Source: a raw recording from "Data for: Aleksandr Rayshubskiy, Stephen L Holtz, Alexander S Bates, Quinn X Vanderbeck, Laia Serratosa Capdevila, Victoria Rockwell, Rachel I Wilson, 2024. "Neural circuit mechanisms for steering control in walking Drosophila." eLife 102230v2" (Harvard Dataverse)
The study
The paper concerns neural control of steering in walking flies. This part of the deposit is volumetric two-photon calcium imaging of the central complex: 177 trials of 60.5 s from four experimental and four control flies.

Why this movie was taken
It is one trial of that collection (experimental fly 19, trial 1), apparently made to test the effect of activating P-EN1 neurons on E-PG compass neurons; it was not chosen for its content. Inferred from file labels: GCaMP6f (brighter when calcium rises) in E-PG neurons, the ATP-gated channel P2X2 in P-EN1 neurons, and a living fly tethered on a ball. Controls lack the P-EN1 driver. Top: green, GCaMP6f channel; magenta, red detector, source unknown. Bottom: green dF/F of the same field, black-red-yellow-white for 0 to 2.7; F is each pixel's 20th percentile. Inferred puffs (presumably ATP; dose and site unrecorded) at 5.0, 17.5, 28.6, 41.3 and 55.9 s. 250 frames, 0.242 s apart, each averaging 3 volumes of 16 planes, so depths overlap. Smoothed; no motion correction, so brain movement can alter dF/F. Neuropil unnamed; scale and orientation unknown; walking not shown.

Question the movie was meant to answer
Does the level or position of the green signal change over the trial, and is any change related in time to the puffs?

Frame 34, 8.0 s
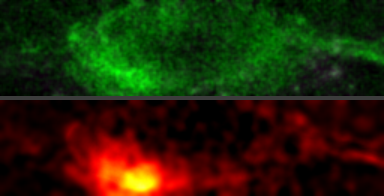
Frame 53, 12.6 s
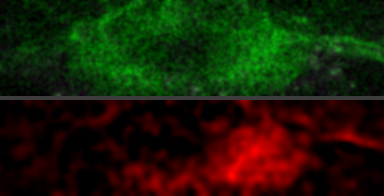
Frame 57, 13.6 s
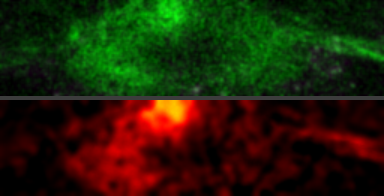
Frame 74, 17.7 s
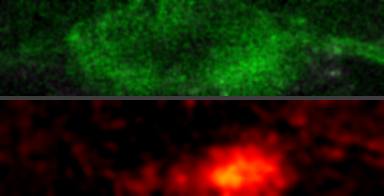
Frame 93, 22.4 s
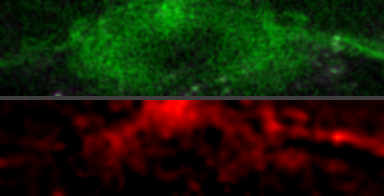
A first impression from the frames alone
A second patch repeatedly appears at nearly the mirror position of the surge site, and could be a cropped midline bump or a paired P-EN1 output. Seen: a discrete patch on the lower non-surge flank recurs in much the same place at 8.0, 8.5, 11.9, 20.7, 42.3 and 56.9 s. It is usually paired with activity on the surge flank, with a weaker bridge between them. The two sites lie roughly symmetrically about the lower midline, and the ring's lower edge reaches the crop. Inference: at least some two-sided states, which the notes read as competing sectors or slow decay, could be one bump centred on lower-midline tissue that is cropped or poorly sampled, so that only its shoulders show. Alternatively, P-EN1 cells from the two bridge halves, which are known to project with opposite offsets, could excite two ring sites. The two explanations make different predictions. The crop cannot explain two-sided states that lie on the mid or upper flanks, such as 28.2 and 44.5 s.

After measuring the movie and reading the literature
Some paired compass patches hide one dim-centred bump
In one fly recording, the compass signal looked split into two patches at the bottom of the ring in 7 episodes; in 3 of them the dim tissue between was as active as the patches, as expected of a single patch crossing it, and in 4 the cause could not be decided.

The movie shows E-PG compass neurons in the ellipsoid-body ring while P-EN1 cells are puffed with ATP at the bridge centre, as the paper states. The reader saw a patch on the lower left, opposite the puff-driven surge, and proposed a poorly sampled midline bump or a paired P-EN1 output. Neither can be settled here: that needs uncropped planes or bridge imaging.

The left patch is real. It peaks near -30 degrees, well above noise. Both flanks are active together in 7 events. Some listed times are different: 8.0 s is one left bump, and 11.9 and 20.6 s are weak.

The display does bias the gap. The divisor at the lower midline is about 0.20, while the tissue's baseline is about 0.10, so relative signal there is drawn about half size. Raw signal also dips because the tissue is dim. Averaging 16 planes and 0.24 s of time could further merge or split bumps.

I asked whether the midline is brighter than light leaking from both flanks would make it. It is in 3 of 7 events (7.7, 8.5-9.0 and 53.7-54.0 s), by 2.3 to 2.7 standard deviations, and not in the other 4. The first two adjoin and may be one episode. These three are best read as one bump crossing dim tissue; 53.7 s falls in a sweep 12.4 s after a puff. The same test sees single bumps on the bright left ring in 5 of 5 events but fails in large single surges on the right, so the 4 negatives do not prove two sites. In another fly, activity crosses the lower midline after 4 of 4 puffs without a true gap, though raw signal shows one.

The other 4 events may be hand-overs of one bump blurred by calcium decay. Movement of 3 to 8 pixels affects 26.4-26.6 s and the end of 56.4-57.4 s. A side-tract axon strand gave conflicting evidence.

Paired P-EN1 output is not excluded. The left flank rises after 2 of 5 puffs, but not after the other 3, which include the two largest surges. Three events begin 4 to 12 s after a puff, and fly17_trial30 has no equal partner in 4 of 4 puffs. The P-EN shift is known anatomy.

The nearest paper opened, the source, reports a single bump and used sector-wise baselines. What remains is technical: a real patch whose separation is a display and dim-tissue effect in 3 of 7 events and undecided in 4. The control fly was too noisy to test, and the crop's own share was not measured.

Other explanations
1. Hand-over between two positions of one bump, blurred by calcium decay and 0.242 s frames. About 0.35 as the main account; fits the 4 of 7 events without midline excess (26.4, 42.1, 45.3, 56.4-57.4 s). For: at 56.1 s a left bump is already present as R rises. Against: does not give the midline excess in the other 3. Not directly tested.
2. Paired P-EN1 output of the two bridge halves. About 0.1. For: dye seen in the centre of the bridge, P-EN shift about +/-45 deg, L rises after 2 of 5 puffs, and after the last puff both flanks rise together. Against: 3 of 5 puffs lack it, including the two largest surges; events also at 26.4, 45.3 and 53.7 s, 4.0-12.4 s after a puff; fly17_trial30 has no equal partner in 4 of 4.
3. Brain movement. About 0.1 as main cause; possible at 26.4-26.6 and 57.1-57.4 s (3-8 px), unlikely in the other 5 events.
4. Crop alone. Not separable here; the dim F and floor lie inside the field. It cannot explain mid- or upper-flank pairs (28.2, 44.5 s), as the reader says.

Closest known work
Nearest, opened in part: PMC12279373, same data; single bump and stereotyped jump. Left as new: only that a floored pixelwise divisor over dim midline tissue can make a bump look split in 3 of 7 events, which is a technical point.
PMC5440168 (opened, keyword passages): P-EN cells of each bridge half project to shifted ellipsoid-body tiles; one ring bump gives two bridge bumps. No two-patch ring state in the passages read.
PMC9477501 (opened, keyword passages): P-EN outputs about +/-45 deg from the E-PG bump; basis of the paired-output rival.
PMC5529380 (opened, keyword passages): model; unilateral bridge input moves the bump, bilateral input converges on one ring region.
PMC9584540 (abstract only): theory of multiple bumps. Green et al. 2017 and 2019, cited by the source, not found in searches.

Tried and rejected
- Axon strands as a phase readout free of the crop: strand/R .14 in two-sided and .52 in R-only frames (p = .0014, frames treated as independent), but R-like at 8.5-9.0 s and low in moved frames; not relied on.
- Background subtraction of .05 raises the midline but exceeds measured background (.012); not relied on.
- A static bright dot near (194,90) makes a notch at 0 deg in the first own-F arc; excluded in a check.
- The CI test of M against the smaller flank alone counted 42.1 and 26.1-26.6 s as filled; the spill test does not, so these were dropped.
- My first draft called the separation mostly a display effect; the event count (3 of 7) does not support that.

